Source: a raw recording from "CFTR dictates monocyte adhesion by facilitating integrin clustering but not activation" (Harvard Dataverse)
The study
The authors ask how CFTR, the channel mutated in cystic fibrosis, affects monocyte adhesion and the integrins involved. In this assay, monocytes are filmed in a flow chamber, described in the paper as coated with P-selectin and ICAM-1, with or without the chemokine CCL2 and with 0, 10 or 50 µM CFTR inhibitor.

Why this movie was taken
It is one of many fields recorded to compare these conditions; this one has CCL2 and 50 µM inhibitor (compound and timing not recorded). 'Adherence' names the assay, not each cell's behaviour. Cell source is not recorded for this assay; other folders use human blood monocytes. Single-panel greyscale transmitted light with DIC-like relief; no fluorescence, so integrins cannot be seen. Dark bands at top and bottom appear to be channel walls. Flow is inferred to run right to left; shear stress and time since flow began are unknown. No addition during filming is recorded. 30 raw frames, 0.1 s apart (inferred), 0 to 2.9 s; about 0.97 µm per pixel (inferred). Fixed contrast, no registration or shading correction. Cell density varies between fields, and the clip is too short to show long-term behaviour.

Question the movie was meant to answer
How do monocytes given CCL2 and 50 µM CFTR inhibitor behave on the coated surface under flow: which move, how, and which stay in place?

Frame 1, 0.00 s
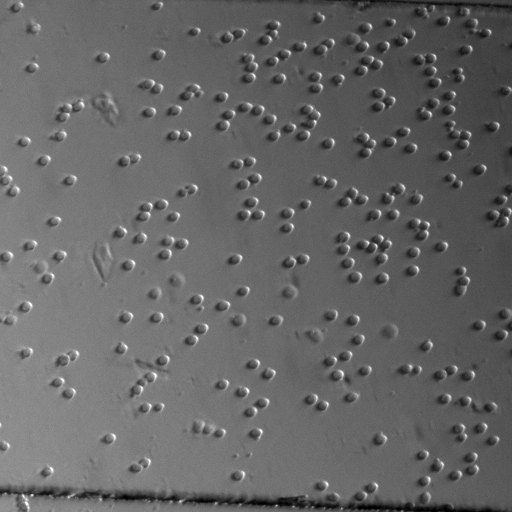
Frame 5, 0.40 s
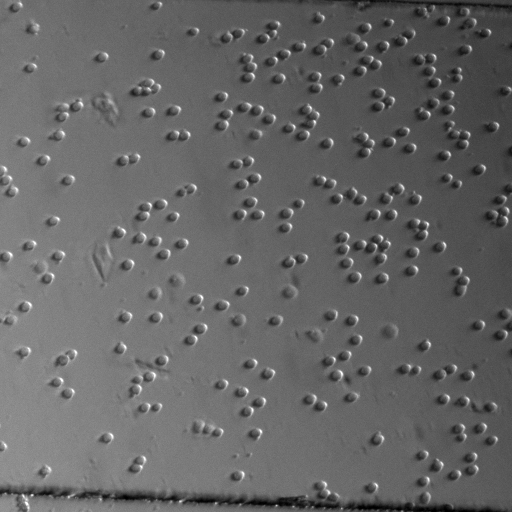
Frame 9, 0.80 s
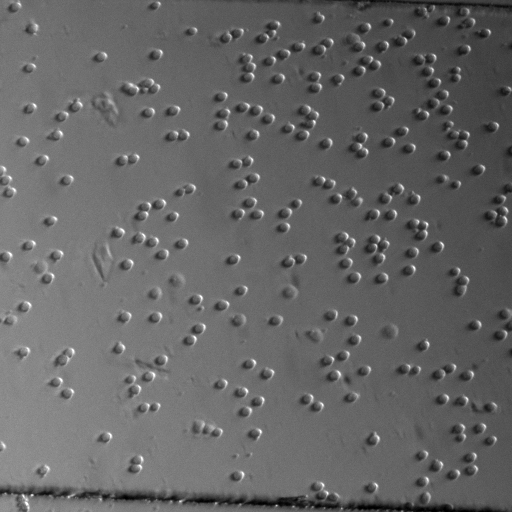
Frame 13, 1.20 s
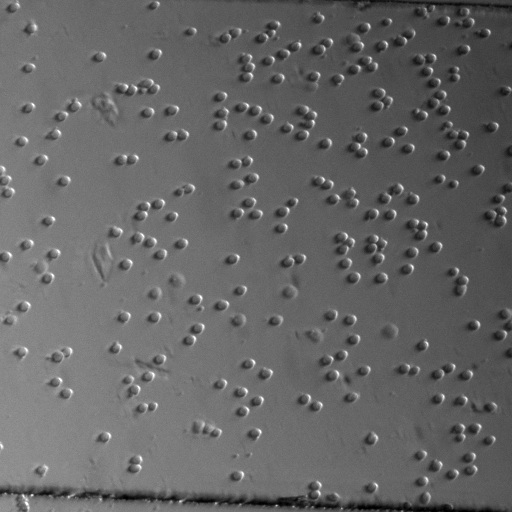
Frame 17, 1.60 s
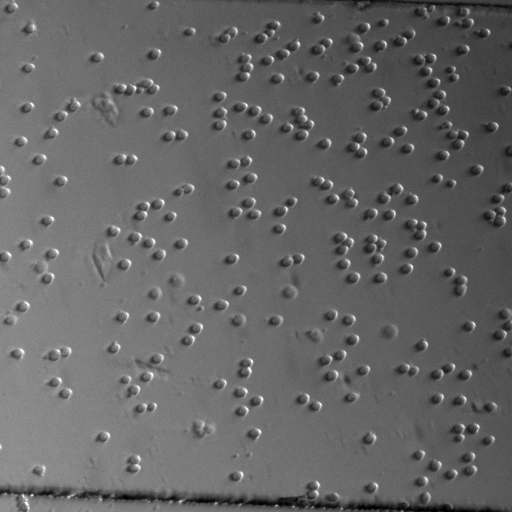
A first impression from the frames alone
Recently released cells let go again: a possible weakly held subpopulation. Frames: a cell released at 0.1-0.3 s and stopped in a row is swept off at 2.1 s. A round cell that slips against pale bodies at 1.3-1.4 s is gone by 1.7 s. The cell that joins a mid-channel pair at 0.5-0.6 s is probably the one that moves past both partners at 2.6-2.7 s, though an identity swap inside that trio cannot be excluded. Repeats within under 3 s, when most of about 200 cells never slip, suggest that events are not evenly shared. Other recaptured cells stay held to the end, so this is not universal. Inference: some cells may carry too little PSGL-1 or too few microvilli, or their new bonds may need time to mature.

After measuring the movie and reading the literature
A few cells slip twice; weak subpopulation unproven
Of 13 cells seen to slip and catch again in this clip, two (perhaps three) slipped a second time, but only 1 of 30 did so in five other clips, so the clips neither show nor rule out a special class of weakly held cells.

What the claim needs is a cell's release hazard after recapture compared with that of cells that have not slipped, over minutes, and staining of the receptors. Neither exists here. What can be counted is this: in the main movie 2 clear and 1 uncertain second slips among 13 recaptured cells; in five other movies, 1 among 30.

Monocytes on P-selectin and ICAM-1 are expected to be held by short-lived bonds, and the 'stuck' cells here mostly creep: medians of 1.7-2.9 px/s across six movies. Against that background, one cell released at 0.1-0.3 s stopped in a row and was swept off at 2.1 s. Another, resting on pale bodies from the start, slipped at 1.3-1.4 s and was gone at 1.7 s: a detachment in two steps, not a recently released cell. In a mid-channel trio a cell moved past its partners at 2.5-2.7 s, but images overlap and a swap is possible.

In the main movie three second slips in 18 cell-seconds compare with 0.4 expected from 15 first slips in 688 cell-seconds, p = 0.011. Without the trio p = 0.07; without the two-step cell too, p = 0.34; with an extra rearrangement counted, p = 0.001. The other five movies give a ratio of 1.3 (0.03-7.5) and all six 3.4 (0.9-9.3). The result turns on single events, first noticed by eye in the same movie. Chance alone is not comfortable either: three in any one of six movies is expected in 1.5% of simulations.

I had suspected unstable lodging against neighbours. My tests do not support it as the cause: contact time is so common after recapture that three of three lodged repeaters is unremarkable, 20 contact cell-seconds elsewhere gave no second slip, and the link between contact and first slips vanishes under a stricter cell cut. Slips are not evenly shared, since the slowest creepers slip least (3 against 8.8 expected, p = 0.02). That is a graded difference in rolling, and the repeaters shared no signature: one crept fast, one at the median, one was still.

So the slips are seen; their cause is untested. Ordinary stop-and-go rolling, with chance and selection, is my best reading; bonds still maturing is the main rival and a durable weak class is least supported. Consecutive tether breaks with jumps are already described in neutrophils on P-selectin (PMC4928115); only a small count after recapture is added. Raw single frames exclude averaging artefacts, but the 2.9 s excerpt hides earlier slips and truncates follow-up. The source paper could not be read. The study's 60 s recordings are the place to measure this.

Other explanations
1. Immature or lost bonds after recapture, so hazard is briefly raised (about 20%). For: case 1 crept faster than 98% of cells before leaving; new arrivals in other4 held 0.2-0.3 s; case 2's steps were ~0.3 s apart. Against: cases 1 and 3 left 1.7-2 s after recapture; 1 second slip in 30 recaptures elsewhere. Untested: hazard against time since recapture (4 events are too few).

2. Stable weakly held subpopulation, low PSGL-1 or few microvilli (about 10%). For: slips are not evenly shared; the slowest quartile in frames 1-7 had 3 of 35 later slips against 8.8 expected, stratified p = 0.02. Against: that is a graded rolling/near-arrest difference and says nothing about second slips; case 3 crept at the median rate and case 2 was still. Untested: PSGL-1, microvilli, integrins.

3. Chance plus selection (counted inside the 60%). For: the events were picked by eye from this movie; removing case 3 or cases 2 and 3 removes significance. Against: with equal hazard within each movie, 3 or more second slips in any of six movies is expected in 1.5% of simulations, and 4 or more in total in 4.0%.

4. Identity error: open for case 3, excluded for case 1, unlikely for case 2.

CFTR inhibition or CCL2: not testable with these counts.

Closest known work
Nearest: PMC4928115 (opened, passages). Neutrophils rolling on P-selectin jump when a tether breaks; some show multiple consecutive breaks, and one broke several within ~0.5 s with a very large jump. Same: repeated slips of one cell in under a second. Differs: mouse neutrophils, labelled tethers, 10 dyn/cm2, no recapture hazard. Left as new here: only a count of second slips after recapture in monocytes (4 of 43, one of uncertain identity), with no established excess.

PMC5663538 (opened, passages): persistence of selectin rolling differs between metastatic and leukocytic cells. Same: sustained hold as a measured trait. Differs: compares cell types, not a cell's slip history.

PMC13685610 (opened, passages): later study of integrin clustering and actin cortex; passages read do not treat slips.

PMC3656870 (not opened; abstract opening): THP-1 arrest on VCAM-1 through individually anchored tethers; different ligand.

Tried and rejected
Drift, duplicated frames, brightness change: not found. Second release in other3: cell rolled out of frame. Tracker losses from overlap, debris and wall texture removed by eye. Contact as the cause of second slips: not supported. Contact as a cause of first slips: positive at one detection cut, absent at a stricter one. Creep as a common marker of weak hold: fast, median and zero in the three repeaters. Identity in case 3: frame 27 overlap prevents it. Hazard over minutes, receptor staining, blinded scoring: not possible here. Source paper: unavailable.

Could processing have produced it? Not projection or averaging: frames are single raw exposures. Excerpting matters: a 2.9 s clip hides earlier slips, so 'first slip' means first seen, and cuts off follow-up after recapture. Choosing the clip's striking events matters more.

